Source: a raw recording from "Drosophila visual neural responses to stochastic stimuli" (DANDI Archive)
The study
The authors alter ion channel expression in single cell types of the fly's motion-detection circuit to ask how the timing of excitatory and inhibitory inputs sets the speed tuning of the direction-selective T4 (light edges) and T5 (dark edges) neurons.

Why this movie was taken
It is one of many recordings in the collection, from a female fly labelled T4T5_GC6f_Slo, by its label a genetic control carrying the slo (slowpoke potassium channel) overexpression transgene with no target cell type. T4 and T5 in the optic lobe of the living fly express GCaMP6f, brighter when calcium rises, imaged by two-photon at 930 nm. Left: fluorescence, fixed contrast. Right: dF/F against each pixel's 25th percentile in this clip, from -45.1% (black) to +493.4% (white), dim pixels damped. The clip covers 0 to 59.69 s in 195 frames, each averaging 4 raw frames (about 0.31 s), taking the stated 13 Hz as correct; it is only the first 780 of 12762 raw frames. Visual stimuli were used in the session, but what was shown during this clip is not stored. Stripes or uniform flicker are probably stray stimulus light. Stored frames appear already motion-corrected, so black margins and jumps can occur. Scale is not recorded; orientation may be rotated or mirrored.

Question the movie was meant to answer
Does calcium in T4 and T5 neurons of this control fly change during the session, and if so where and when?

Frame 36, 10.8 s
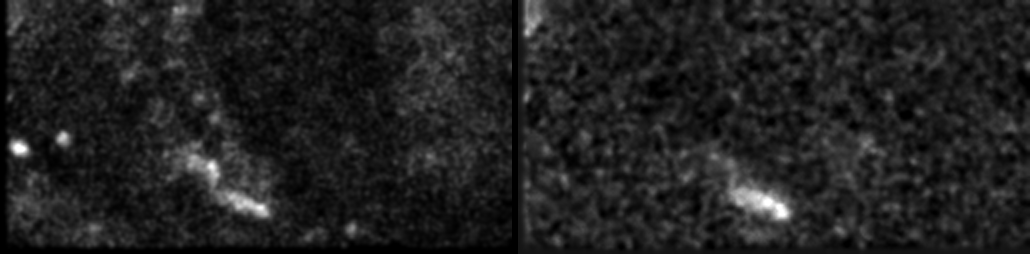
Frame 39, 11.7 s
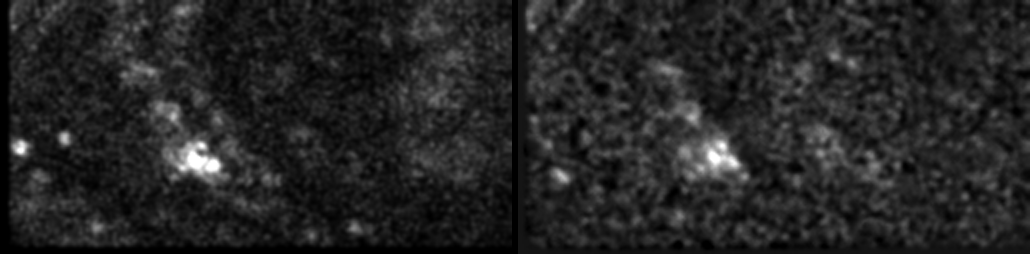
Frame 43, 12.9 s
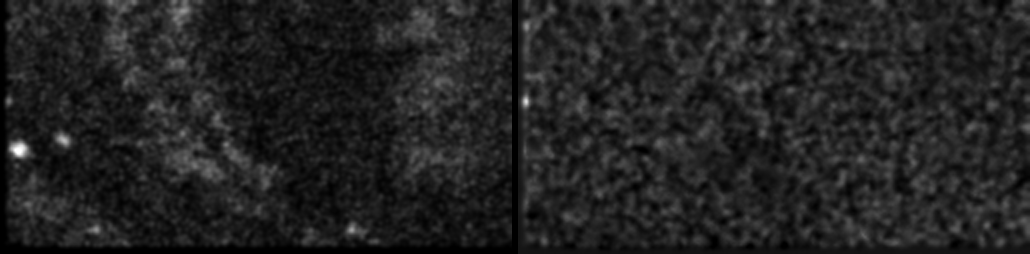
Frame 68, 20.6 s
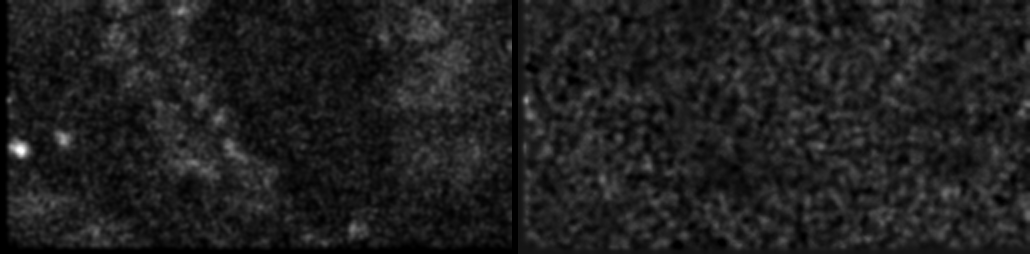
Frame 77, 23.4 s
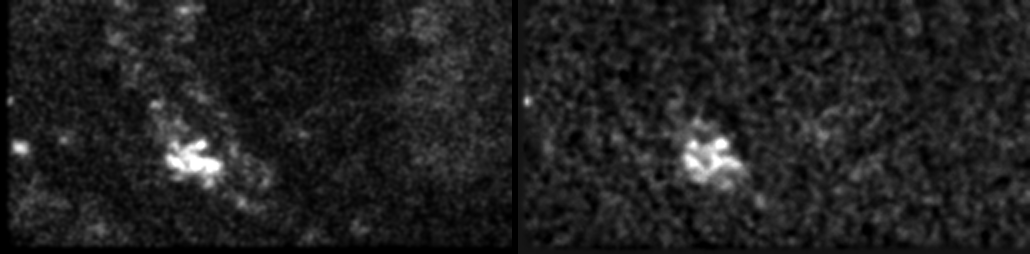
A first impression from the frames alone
Each strand seems to own one sweep direction: upward waves in the outer strand, downward waves in the gap-facing strand, in a four-step 48 s cycle. Seen: the climbs near 11 s and 23 s use the same chain of outer-strand spots (lower lobes, then the two spots above, 11.7 and 23.7 s) while the other strand stays near rest. The main downward runs near 34 s and 46 s are in the gap-facing strand (33.8, 34.5, 45.8 s), and the outer lower stretch leads again at 58.8 s as at 10.8 s. With the glow, the order is brightening-up, darkening-up, brightening-down, darkening-down, brightening-up. Established: neighbouring lobula plate layers are retinotopic and can prefer opposite directions, and each layer receives both T4 and T5. Inference: the strands may be two opponent layers shown light and dark edges in two directions, so wave direction gives stimulus direction and strand choice gives tuning without a stimulus log. The outer-strand cluster that ends the downward burst at 35.4 s is an exception.

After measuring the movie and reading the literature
Neighbouring fly motion layers prefer opposite sweeps
In three of the four flies where it could be tested, one strip of motion-sensing nerve endings responded more strongly when activity swept one way and its neighbour when it swept the other way, which fits the known layered arrangement of these cells.

T4 and T5 neurons detect moving light and dark edges, and their terminals fill four lobula plate layers, each tuned to one direction. The first reader saw two parallel strands, each apparently owning one sweep direction in a 48 s cycle. No stimulus log exists here and only 59.7 s of each recording could be seen, so cause and periodicity are untested.

The sweeps are real. All four main sweeps are strongly ordered: the outer strand upward near 11-12.4 and 23-24.7 s, the gap-facing strand downward near 33.5-34.6 and 45.7-46.9 s (|rho| 0.98-1.00). None of 99 quiet-window fits was as ordered. Averaging four raw frames blurs time to 0.31 s but cannot create sweeps lasting over a second; drift is about 2 pixels against more than 200. A single plane can mix neighbouring terminals, and the short excerpt shows each condition about once.

Ownership is too strong. The main fly's outer strand also answers the downward light wave, at 143 against a quiet 36, and the exceptional burst at 35.4 s belongs to it. In rec_15983062 both strands are swept both ways for light edges, at 334 against 91 and 71 against 193. There the direction of travel is not fixed by the strand; the strength is.

Across flies, three other movies follow the same direction schedule in 11 of 12 windows. The direction preference has the expected sign in 12 of 12 strand-by-polarity cases in the main fly, rec_15983316 and rec_15983062, though one is near noise. It fails in rec_15982721, where all six indices lie between -0.22 and 0.19. Three of four testable flies therefore support opponent strands.

The cycle is only partly right. Four steps are seen; a fifth begins at 58.8 s in the right place but its direction cannot be measured. Extra early events start each light phase, and that at 55.4 s repeats 31.1 s (r 0.90), not 7.4 s (r 0.02). Rec_15982377 is swept upward at 8 and 32 s and lacks the four waves. The stimulus has another component.

The best explanation, about 85% likely for this fly, is two oppositely tuned neighbouring layers of retinotopic T4 and T5 terminals swept by light and dark edges. Which layers and which visual directions is unknown. The arrangement is published: Haag 2017 gives the layer directions and a selectivity near 0.8 for ON and OFF edges, and Henning 2022 maps tuning in retinotopic T4/T5 terminals. That a moving edge should appear as a wave along such a layer is inference. The source paper could not be opened. This is a clear view of known biology and a partial stimulus record, not a new result.

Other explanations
1. Strand-owned travelling wave, spontaneous or propagating: about 2%. Against: tied to stray light, shared schedule, both directions within one strand in 15983062.
2. Processing or motion artefact: about 1%. Against: drift of about 2 px against sweeps of over 200 px, local events of z up to 63, stray light subtracted, 0 of 99 quiet fits.
3. Exclusive ownership, weak opposite responses being optical mixing from the neighbouring strand: about 8%. For: strands are close and the plane is thick relative to terminals. Against: the responses are clearly above quiet (143 against 36+-7 main; 91 against 35+-4 in 15983062). Not excluded.
4. The simple 48 s, four-step cycle describes the whole stimulus: about 10%. Against: early events match at 31.1 and 55.4 s but not 7.4 s; 15982377 has upward outer-strand waves at 8 and 32 s (rho -1.00, -0.96) and a weaker event near 57 s (3 bins, order not measurable).
5. Strands differ in something other than direction tuning (T4 against T5, or field region): about 4%. Against: each strand in the main fly answers both light and dark phases and both run along the same axis. Each direction and polarity was seen about once, so stimulus position or history is confounded with direction.

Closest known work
Nearest: PMC5582866 (Haag 2017, opened): layer 1 front-to-back, 2 back-to-front, 3 up, 4 down; T4 and T5 both project by preferred direction; selectivity about 0.8 per layer with gratings and with ON or OFF edges. Same: layer and direction segregation for both polarities. Differs: known stimuli; the passages read show no wave along a layer. Left as new: nothing in principle, only the direction schedule recovered for these unlogged recordings.
PMC8769539 (Henning 2022, opened): GCaMP6f in T4/T5 terminals, ON and OFF edges in eight directions, retinotopic, graded tuning along layers. Differs: a tuning map, not the travelling response.
PMC5047565 (Yue 2016, opened): lobula plate map of four cardinal directions; diagonal motion activates two regions. Differs: gratings.
PMC12488493 (opened): each T4 type projects to one of four lobula plate layers; preferred direction varies over the eye.
PMC3830704 (Maisak 2013) not available; known only as cited in PMC5582866.

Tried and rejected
A strict 48 s cycle for all activity was rejected by pattern correlations. The early events resembled a second pair of layers (columns C, D), suggesting mixed horizontal and vertical or diagonal edges; the 3 s lag and missing log left this unsettled. C itself was ordered both ways (rho -0.86 at 10.3-13.2 s, +0.81 at 33.2-36 s). First kymograph run for other flies failed on a coding error, repeated in checks. Pixelwise rho for 58.3 s onward disagreed between flies (+0.67, +0.65, +0.19, -0.90) because the clip ends mid-wave, so the fifth step is called unresolved in the main movie.

